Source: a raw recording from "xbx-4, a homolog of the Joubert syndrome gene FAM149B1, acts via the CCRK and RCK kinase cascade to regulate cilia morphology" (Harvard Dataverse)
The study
The collection holds live GFP time-lapses of worm sensory cilia in wild type and dyf-18 mutants (DYF-18 is the worm CCRK kinase), with tagged XBX-4 in AWA, amphid or phasmid neurons. It was made for kymographs and particle velocity measurements. All deposited recordings are included, both those used for kymographs and those set aside, so neither movement nor its absence should be assumed.

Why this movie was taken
It is one of the dyf-18 mutant AWA recordings. The head of a live worm is imaged at the cilia of the AWA olfactory neuron. Grey is XBX-4::GFP, expressed from a gpa-4-derived AWA promoter (promoter and tag order inferred from the file name); dendrites and autofluorescence may also show. Single plane, one panel, 0.133 µm per pixel (field about 68 µm), 240 frames 0.301 s apart, 0 to 71.9 s. No stimulus is recorded; age, immobilisation and orientation are unknown. Light smoothing, fixed contrast with gamma 0.5 (bright spots may clip), no bleach correction. The stack was probably motion-aligned, so shifting black edges and whole-image jumps or rotations can be artefacts.

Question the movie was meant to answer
Where is XBX-4::GFP in AWA cilia without normal DYF-18, and does any of it move along them; if so, in which direction and how fast?

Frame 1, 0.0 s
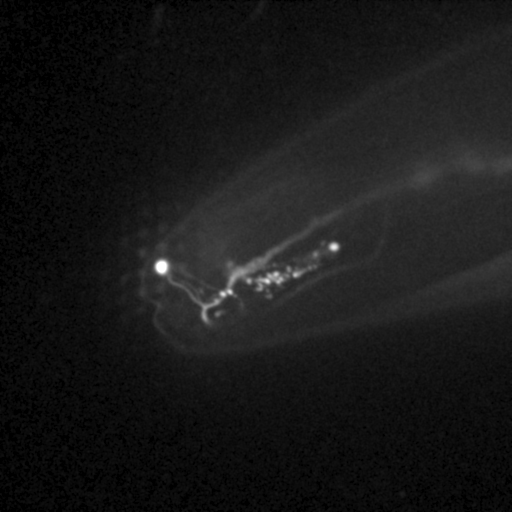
The frame shows the front end of a living worm, where the AWA olfactory neuron extends its dendrite toward the nose and ends in a cilium, normally a many-branched sensory arbor wrapped distally by the amphid sheath glia [PMC3965213]. Kinesin motors carry intraflagellar transport (IFT) cargo toward ciliary tips and dynein returns it. DYF-18/CCRK acts upstream of the MAK-family kinase DYF-5, which restrains AWA ciliary elongation and promotes branching; losing either kinase elongates cilia [PMC9391949]. This recording asks where XBX-4::GFP sits without DYF-18, and whether it travels with IFT.

At the start, XBX-4 faintly fills the dendrite and increases toward its ending. Beyond a narrowed stretch with two bright puncta, which probably includes the ciliary base, the cilium forks into one short curved process and one long, thin process reaching the nose, about 11 to 12 µm from the puncta. Finer material is also present: a faint second strand from the puncta toward the nose, an arc curving rearward from the puncta and a patch beside the fork. The cilium therefore looks elongated and sparse but not unbranched, although the strand could belong to the partner AWA. The intense body at the nose, clipped at its core, may be XBX-4 in a swollen tip; the evenly spaced faint dots around it are optical copies, not vesicles.

More puncta lie beside the dendrite, ending in a large spot about 15 µm behind the pair. They may be vesicles taken up by glia, part of another process, or autofluorescence. One frame cannot reveal movement.

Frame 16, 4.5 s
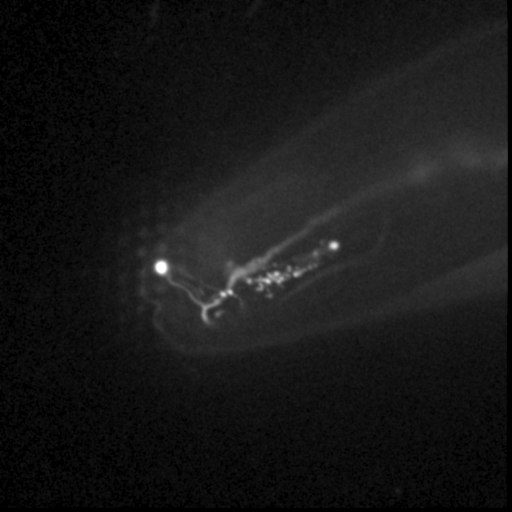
XBX-4 keeps the same distribution over these 4.5 s: the dendrite ending, the two puncta in the narrowed stretch, the curved process, the long process and the body at the nose hold their places relative to one another. IFT in other worm cilia usually runs at about 0.5 to 1.3 µm/s, enough to carry a particle 2 to 6 µm here, so these bright pools are not moving as IFT trains. They are more likely retained at the base and tip. No particle can be followed along the long process, but faint trains could be hidden by XBX-4 filling the cilium, so this does not show that transport has stopped.

The head itself begins to move after about 3.5 s. Marks outside the worm shift about 0.65 µm noseward relative to the neuron; if they are stationary, the head slipped or contracted backward. The dendrite far behind also swings about 0.7 µm. The puncta lose roughly a tenth of their brightness, as does much of the ending, more like a small focus change or bleaching than departure of XBX-4.

The puncta beside the dendrite keep their arrangement, which suits anchored or stored material but does not identify it.

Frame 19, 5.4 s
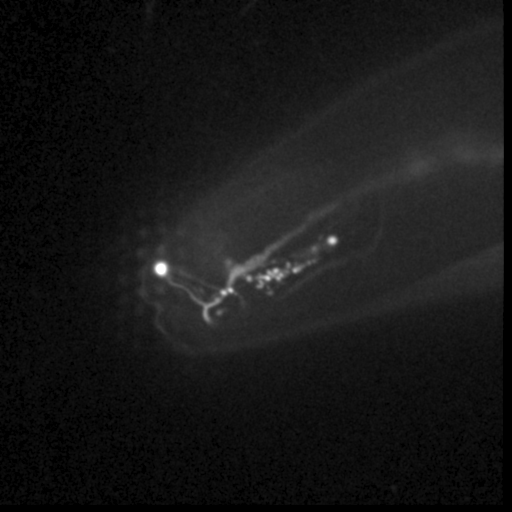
The worm's head turns while XBX-4 keeps its distribution inside the AWA ending. Over 0.9 s the large spot beside the dendrite shifts about 0.9 µm relative to the nose body, and the cilium's fork and the dendrite swing with it, the front tissue by a little over 2°, keeping their spacing. A slight muscle-driven head movement, residual alignment, or both could cause this; neither is transport.

The shift matters because about 1 µm/s falls within the usual IFT speed range, so any velocity must be measured along the cilium itself. By that measure, the two puncta near the presumed base stay about 1 µm apart and keep their place beside the fork of the cilium, while the body at the nose stays at the end of the long process. This again suggests retained pools, and no particle is traceable between them. The interval is too short, and the long process too faint, to rule out slow or dim trains.

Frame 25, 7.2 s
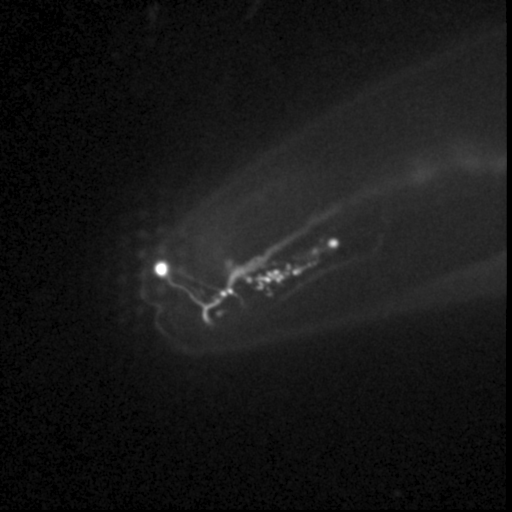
The AWA ending keeps its XBX-4 pools in place while the worm's head ends one swing and starts back. The earlier turn carries the large spot beside the dendrite about 0.2 µm further by 6.0 s; the head then reverses, and by 7.2 s the spot has returned by about 0.5 µm. The dendrite far behind the nose ends about 1 µm from where it began, the large spot about 0.3 µm, and the nose body hardly moves. Displacement that grows with distance from the nose points to a rotation of roughly 1°, from a weak head muscle contraction, imperfect alignment or both, not to cargo carried by motors.

In these 1.8 s, IFT at the usual speeds would carry a particle about 0.9 to 2.3 µm. Yet the two puncta near the presumed base keep their spacing and their distance from the fork, which adds to the case for retained XBX-4. The long process still shows no traceable particle, so transport there is unresolved.

The puncta beside the dendrite turn with it, as expected of material held in head tissue.

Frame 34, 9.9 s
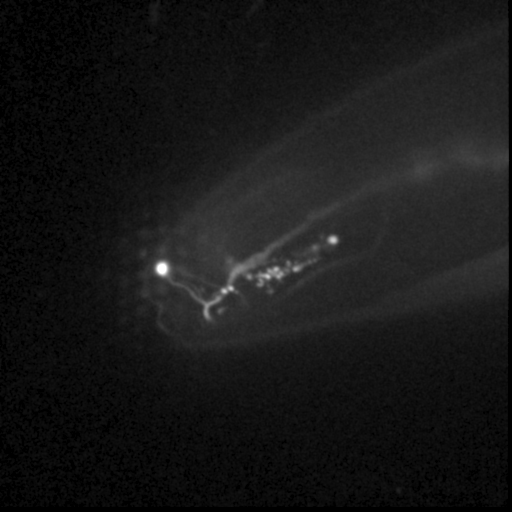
The worm's head keeps making small swings, now with a reversal, while XBX-4 stays in its pools inside the AWA ending. Measured against the nose body, the large spot beside the dendrite drifts smoothly back about 0.4 µm by 8.7 s, then swings the other way by roughly 0.8 µm by 9.9 s, with the dendrite following. This stop-and-go turning is probably weak head muscle activity, though alignment error could contribute. The near body wall also closes toward the nose, so the tissue may be flexing or tilting slightly rather than turning rigidly. The paired puncta and the large spot dim together, which suits a drift out of focus or bleaching rather than XBX-4 leaving the cilium.

Over these 2.7 s, usual IFT speeds would carry a particle about 1.4 to 3.5 µm, yet the two puncta near the presumed base keep their spacing of about 1 µm and their distance from the fork. XBX-4 there still looks retained. No particle separates from them or can be followed along the long process, but dim trains remain possible.

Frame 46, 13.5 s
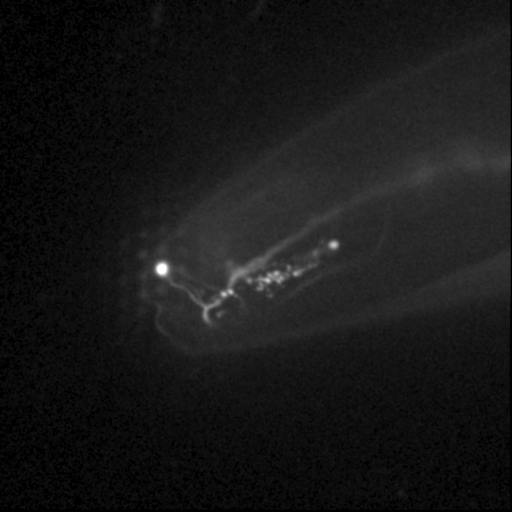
The worm's head pauses and then flexes again, and XBX-4 stays in its pools within the AWA ending. The tissue is still until about 11.7 s, after which everything behind the nose body swings steadily to 13.5 s. The large spot beside the dendrite moves about 0.6 µm and the fork of the cilium about 0.4 µm, while the nearby body wall opens by about 0.5 µm away from the nose body after closing toward it earlier. The fork turns a little over 2° around the nose body but the more distant spot only about 1.5°, so the head is not rotating quite rigidly, which supports flexing or tilting. Weak muscle activity probably drives it.

Over these 3.6 s, usual IFT would cover about 1.8 to 4.7 µm, yet the paired puncta remain about 1 µm apart, the nearer one about 3 µm and the farther about 4 µm from the fork. They again look retained, and no particle is traceable along the long process.

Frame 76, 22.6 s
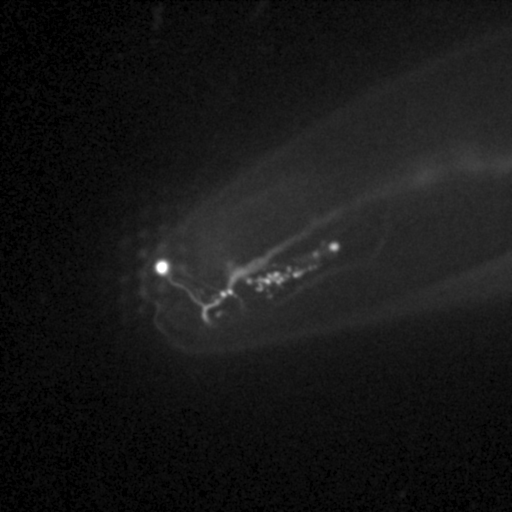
The AWA ending keeps its XBX-4 pools over a span long enough for IFT at the usual speeds to carry a particle about 4.5 to 12 µm, up to the whole visible cilium. The paired puncta near the presumed base stay about 1 µm apart and hold their place relative to the fork, and neither they nor the long process clearly gain or lose signal; the clipped nose body cannot show small changes. This strengthens the case for persistent sites of retention. It does not mean the molecules there are fixed: XBX-4 could arrive and leave at equal rates, and steady brightness would hide that exchange. No particle is traceable along the long process.

The head drifts more slowly now. The large spot beside the dendrite and the nose body shift about 0.3 µm in opposite directions, mostly by 18.1 s, with a partial return afterwards. The fork barely moves, so weak flexing or tilting remains likely.

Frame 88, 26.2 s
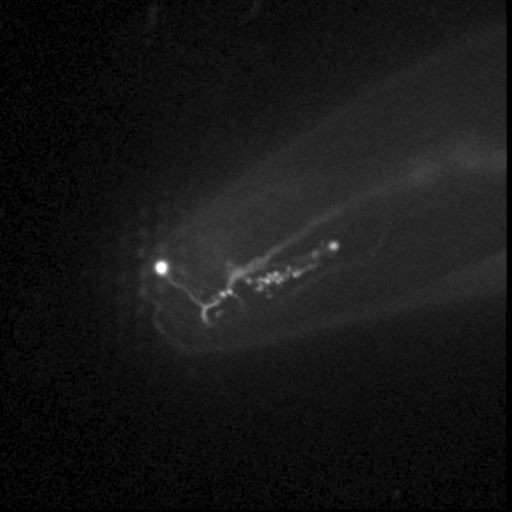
The worm's head probably slides back by about 0.7 µm in the last 1.5 s or so, while XBX-4 keeps its pools in the AWA ending. Alignment hides most of this slide: the neuron stays nearly still while faint marks outside the worm shift the other way by a similar amount, as does the recording's border. If those marks are stationary, the animal slipped or weakly contracted at about 0.5 µm/s. That speed overlaps slow IFT, but it is shared by the whole head.

The front tissue bends little: the fork, the nose body and the large spot beside the dendrite shift by only 0.1 to 0.2 µm, although the dendrite far behind moves about 0.6 µm. As the slide begins, the paired puncta, the cilium and the large spot all dim, the puncta and spot by more than a tenth. Because the spot lies outside the cilium, defocus explains this better than XBX-4 leaving.

IFT at the usual speeds would carry a particle about 1.8 to 4.7 µm, yet the paired puncta near the presumed base stay about 1 µm apart, again consistent with retained XBX-4. No particle is traceable along the long process, so dim transport remains unresolved.

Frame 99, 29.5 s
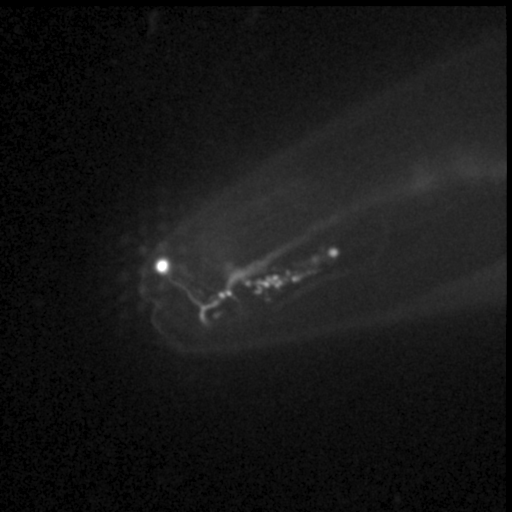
The worm's head holds still until about 28.3 s, then turns with increasing speed, carrying the AWA ending and its XBX-4 pools along. By 29.5 s the large spot beside the dendrite has moved about 1 µm relative to the nose body, most of it in the last 0.6 s. Both the spot and the cilium's fork turn about 2.5 to 3° around the nose body, so the front of the head moves more nearly as one piece than during the earlier flexing. Marks outside the worm shift almost as far as the spot; if they are stationary, the nose actually swung by nearly 1 µm around tissue near the spot. A brief head muscle contraction is probable.

The turn also carries the ending further out of focus. The paired puncta, the curved process and the large spot all sink toward half of their starting brightness, and the second strand nearly vanishes; a loss shared with a spot outside the cilium is not XBX-4 export.

Usual IFT would travel about 1.6 to 4.3 µm in this time, yet the paired puncta stay about 1 µm apart, roughly 3 and 4 µm from the fork. XBX-4 there still looks retained, with no traceable particle in the long process.

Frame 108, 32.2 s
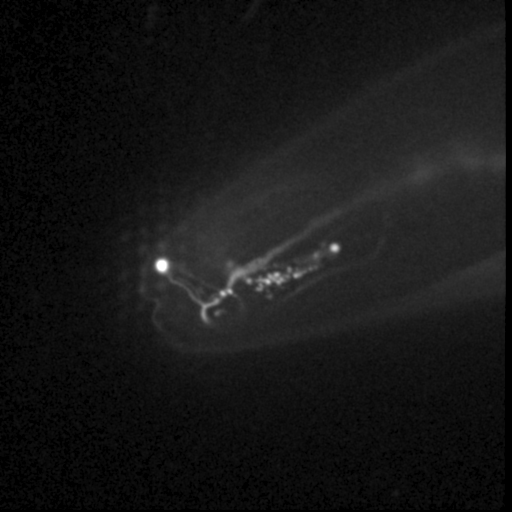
The worm's head pauses until about 30.4 s, then turns and probably tilts, bringing more of the XBX-4-filled ending into focus. By 32.2 s the large spot beside the dendrite has swung about 0.6 µm relative to the nose body, and the dendrite far behind about 1 µm. Several structures sharpen together: the cilium, the puncta beside the dendrite, a thin curved strand behind the large spot, and the faint second strand between the base region and the nose. The paired puncta and the large spot climb from about half to about three-quarters of their starting brightness in the same two seconds. Such a shared change suits refocusing; an axoneme could not grow that far so quickly. The second strand responds more strongly than the main process, so it probably lies at a slightly different depth, which fits a branch or the partner AWA cilium without deciding between them.

The brighter process likewise does not show XBX-4 import. Usual IFT would cover about 1.4 to 3.5 µm, yet the paired puncta stay about 1 µm apart, with no traceable particle despite the sharper view. XBX-4 there still looks retained, though dim transport remains possible.

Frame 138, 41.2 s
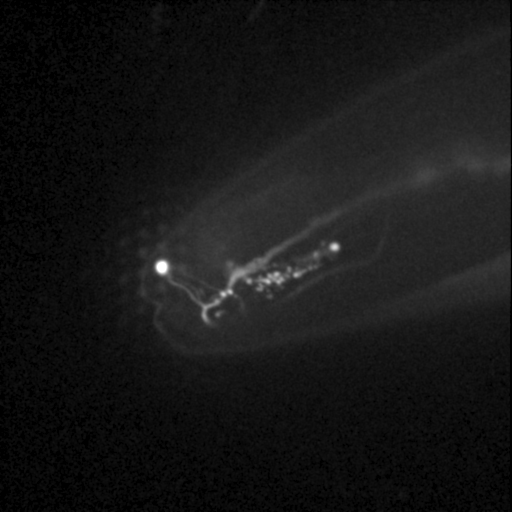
The worm's head completes its tilt back into focus by about 34 s and then settles, and XBX-4 keeps its pools in the AWA ending over 9 s, a second interval in which IFT at the usual speeds could cover about 4.5 to 12 µm. The paired puncta, the large spot and the other puncta beside the dendrite rise together to about nine-tenths of their starting brightness or more. Their earlier fading was therefore mostly defocus, not loss of XBX-4. The paired puncta near the presumed base stay about 1 µm apart, the nearer one about 3 µm from the fork. Persistent retention remains the best reading, although balanced exchange would look the same. No particle is traceable along the long process.

The cilium then stays sharp, with no visible outgrowth or shortening. The thin strand curving around the large spot becomes more continuous by about 33.7 s and then persists, through the same tilt; its identity is unclear.

Marks outside the worm shift about 0.7 µm relative to the head. If they are stationary, the head crept noseward in small steps, roughly reversing the earlier backward slide.

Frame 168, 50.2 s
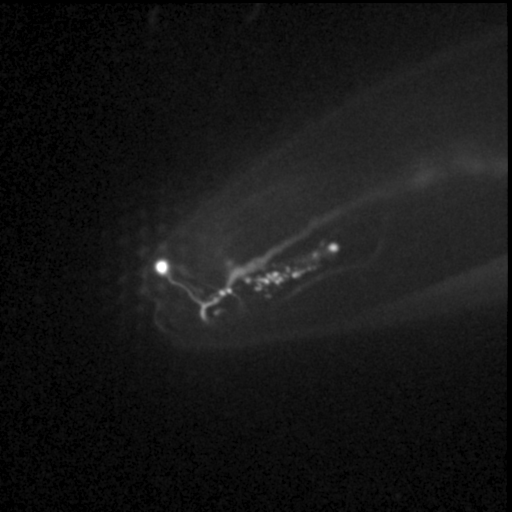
The worm's head stays nearly still until about 47 s, then probably slips or contracts backward by about 0.6 µm, while XBX-4 keeps its pools in the AWA ending. Marks outside the worm and the recording border shift together toward the nose relative to the neuron, as during the slide near 26 s. The front tissue also deforms slightly: the fork moves about 0.3 µm and the body wall beside it draws in by about 0.5 µm, while the nose body and large spot hardly shift.

From about 45.5 s, just before the slide, the ending fades again. The second strand toward the nose and the end of the curved process lose the most, and the paired puncta and the large spot outside the cilium lose a similar sixth or so. A small tilt out of focus is likelier than loss of XBX-4 or ciliary shortening; bleaching may contribute.

The paired puncta remain about 1 µm apart, the nearer still about 3 µm from the fork, in a third span of 9 s. Retention still fits, but no particle is traceable along the long process, so dim transport remains unresolved.

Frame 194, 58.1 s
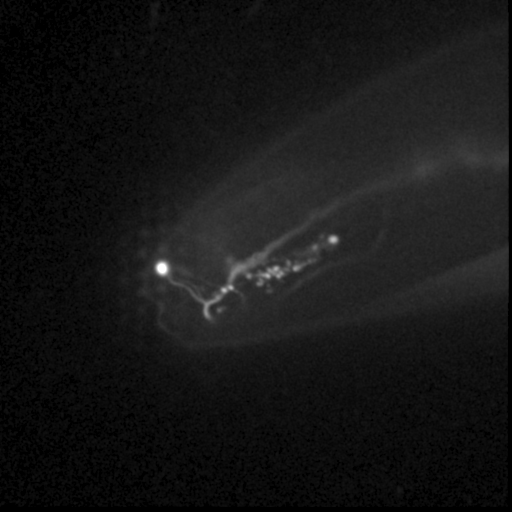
The worm's head rests for nearly 7 s, then bends quickly, and the AWA ending turns with it while keeping its XBX-4 pools. Almost all the motion falls between about 56.9 and 58.1 s, when the large spot beside the dendrite swings about 1.2 µm relative to the nose body. The spot turns about 3° around that body but the fork about 4°, and the fork draws roughly 0.25 µm closer to the nose body, so the front tissue bends or tilts as it turns. The dendrite farther back shifts only about 1.2 µm, less than rigid rotation would give, so the head probably flexes behind the spot as well. That favours a brief muscle contraction over alignment error alone.

During the rest and the turn, the paired puncta near the presumed base stay about 1 µm apart and about 3 µm from the fork. Any net drift is below roughly 0.1 µm, or about 0.01 µm/s, far slower than usual IFT, so they are retained pools. No particle is traceable along the long process, and dim trains there remain unresolved.

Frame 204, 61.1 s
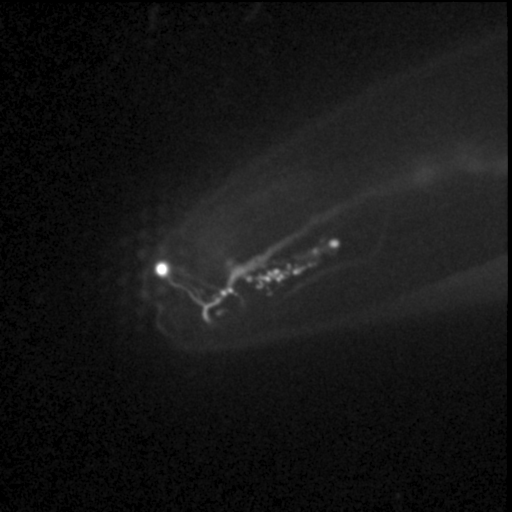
The worm's head swings weakly back and forth and tilts slightly, while the AWA ending keeps its XBX-4 pools. Relative to the nose body, the large spot beside the dendrite moves about 0.2 µm one way by 59.6 s, then about 0.7 µm back, mostly in the last 0.6 s. The dendrite far behind ends about 0.6 µm from where it began. Weak head muscle activity is again probable, although alignment error could contribute.

The part of the second strand near the paired puncta becomes clearer while the puncta, the curved process and the large spot dim a little. Opposite changes in neighbouring structures suit a tilt that favours one depth over another, so neither XBX-4 arriving in the strand nor leaving the puncta is needed to explain them. Whether the strand is a branch or the partner cilium remains open.

Usual IFT would cover about 1.5 to 3.9 µm, yet the paired puncta stay about 1 µm apart and the nearer one about 3 µm from the fork. They still look retained; no particle is traceable along the long process.

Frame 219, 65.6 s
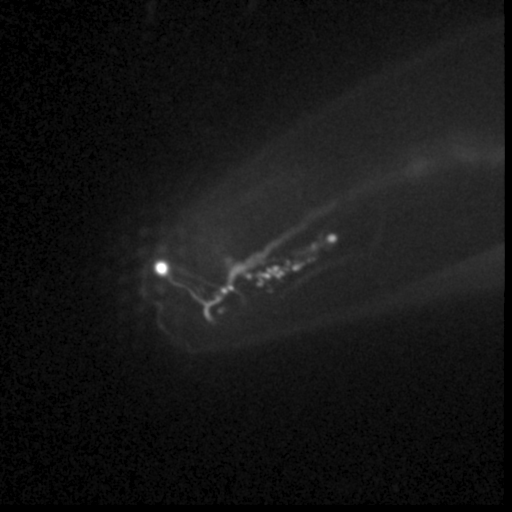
The worm's head makes a larger back-and-forth swing, carrying the AWA ending and its XBX-4 pools with it. Relative to the nose body, the large spot beside the dendrite moves about 1.2 µm one way by 63.2 s, mostly before 62.0 s, then about 1.7 µm back by 65.6 s, passing its starting place. The fork reverses with it, and both turn roughly 3 to 4° and then 4.5 to 5.5° around the nose body, so the front tissue moves almost as one piece. Alternating head muscle contractions probably drive this. The return runs at about 0.7 µm/s, squarely within the IFT range, but tissue and cilium share it.

A small patch beside the fork becomes more compact while the strand behind the spot dims, which suits a slight tilt.

IFT at the usual speeds would cover about 2.3 to 5.9 µm, yet the paired puncta remain about 1 µm apart and the nearer about 3 µm from the fork. Retention holds through the reversal, with no particle traceable along the long process.

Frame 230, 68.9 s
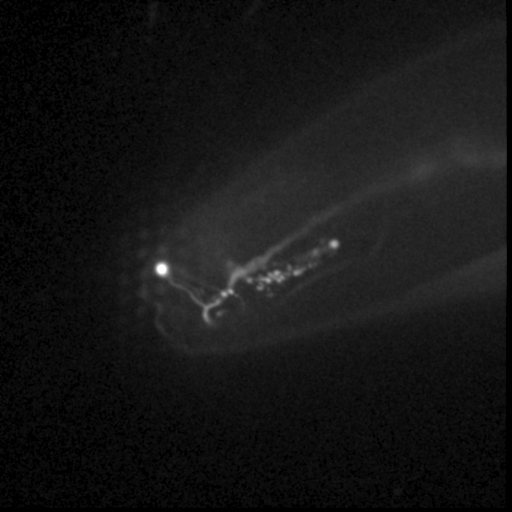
The worm's head finishes one small swing and reverses again, carrying the AWA ending with its XBX-4 pools. Relative to the nose body, the large spot beside the dendrite drifts a further 0.2 µm or so in its previous direction by 66.2 s and pauses. It then moves about 0.8 µm back between roughly 67 and 68.9 s, slower than the last reversal. The spot and the cilium's fork both turn about 1.5° over the whole interval, so the front tissue again moves nearly as one piece, probably under weak head muscle activity.

The second strand toward the nose fades slightly while the patch beside the fork spreads, which suits another small tilt rather than XBX-4 leaving.

Usual IFT would cover about 1.7 to 4.3 µm, yet the paired puncta remain about 1 µm apart and the nearer one about 3 µm from the fork. These XBX-4 pools have now persisted for nearly 69 s without DYF-18. No particle is traceable along the long process, leaving dim transport or balanced exchange possible.

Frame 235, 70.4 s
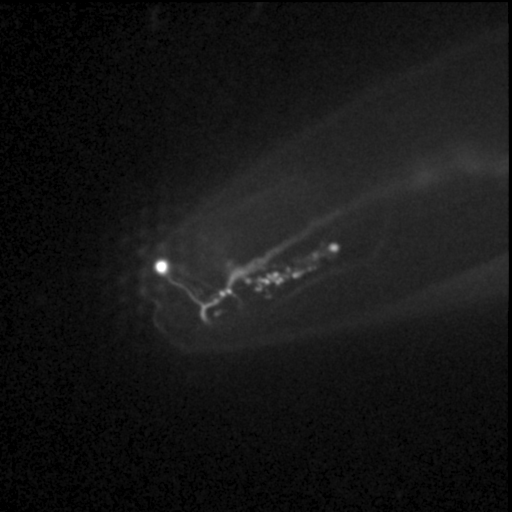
The worm's head swings quickly and then rests, carrying the AWA ending and its XBX-4 pools. The large spot beside the dendrite moves about 0.8 µm relative to the nose body, nearly all of it by 69.8 s. The fork and the spot turn about 2 to 2.5° around that body, and the dendrite far behind shifts about 1.2 µm, close to rigid rotation. Marks outside the worm hold position with the spot better than with the nose, so if they are stationary the nose itself swung about 1 µm, as near 29 s, probably through a brief muscle contraction.

Usual IFT would cover about 0.8 to 2 µm, yet the paired puncta stay about 1 µm apart and the nearer one about 3 µm from the fork. After 70 s, XBX-4 clearly reaches this cilium without DYF-18 and probably concentrates near its base and tip. No particle is traceable along it, so neither transport speed nor absence of transport can be assigned.

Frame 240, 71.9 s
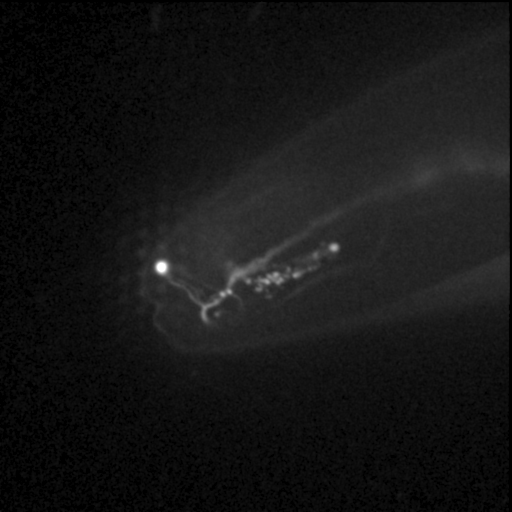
The AWA ending rests and keeps its XBX-4 pools as the recording ends. Over 1.5 s the fork, the nose body and the large spot beside the dendrite hold their places to within about 0.1 µm, so the head's swinging has paused. The thin arc curving rearward from the paired puncta, present since the start, looks slightly longer, while the patch beside the fork becomes more compact. This small shared change suits a slight tilt or refocusing better than growth. The arc may be another fine branch of the cilium, or an ectopic branch from the periciliary membrane at its base, which AWA can form when IFT is impaired [PMC11593760]; the movie cannot say which.

Usual IFT would cover about 0.8 to 2 µm, yet the paired puncta stay about 1 µm apart, with the nearer about 3 µm from the fork, as they have throughout. Without DYF-18, XBX-4 still occupies the cilium; direction and speed of any transport remain unmeasured.

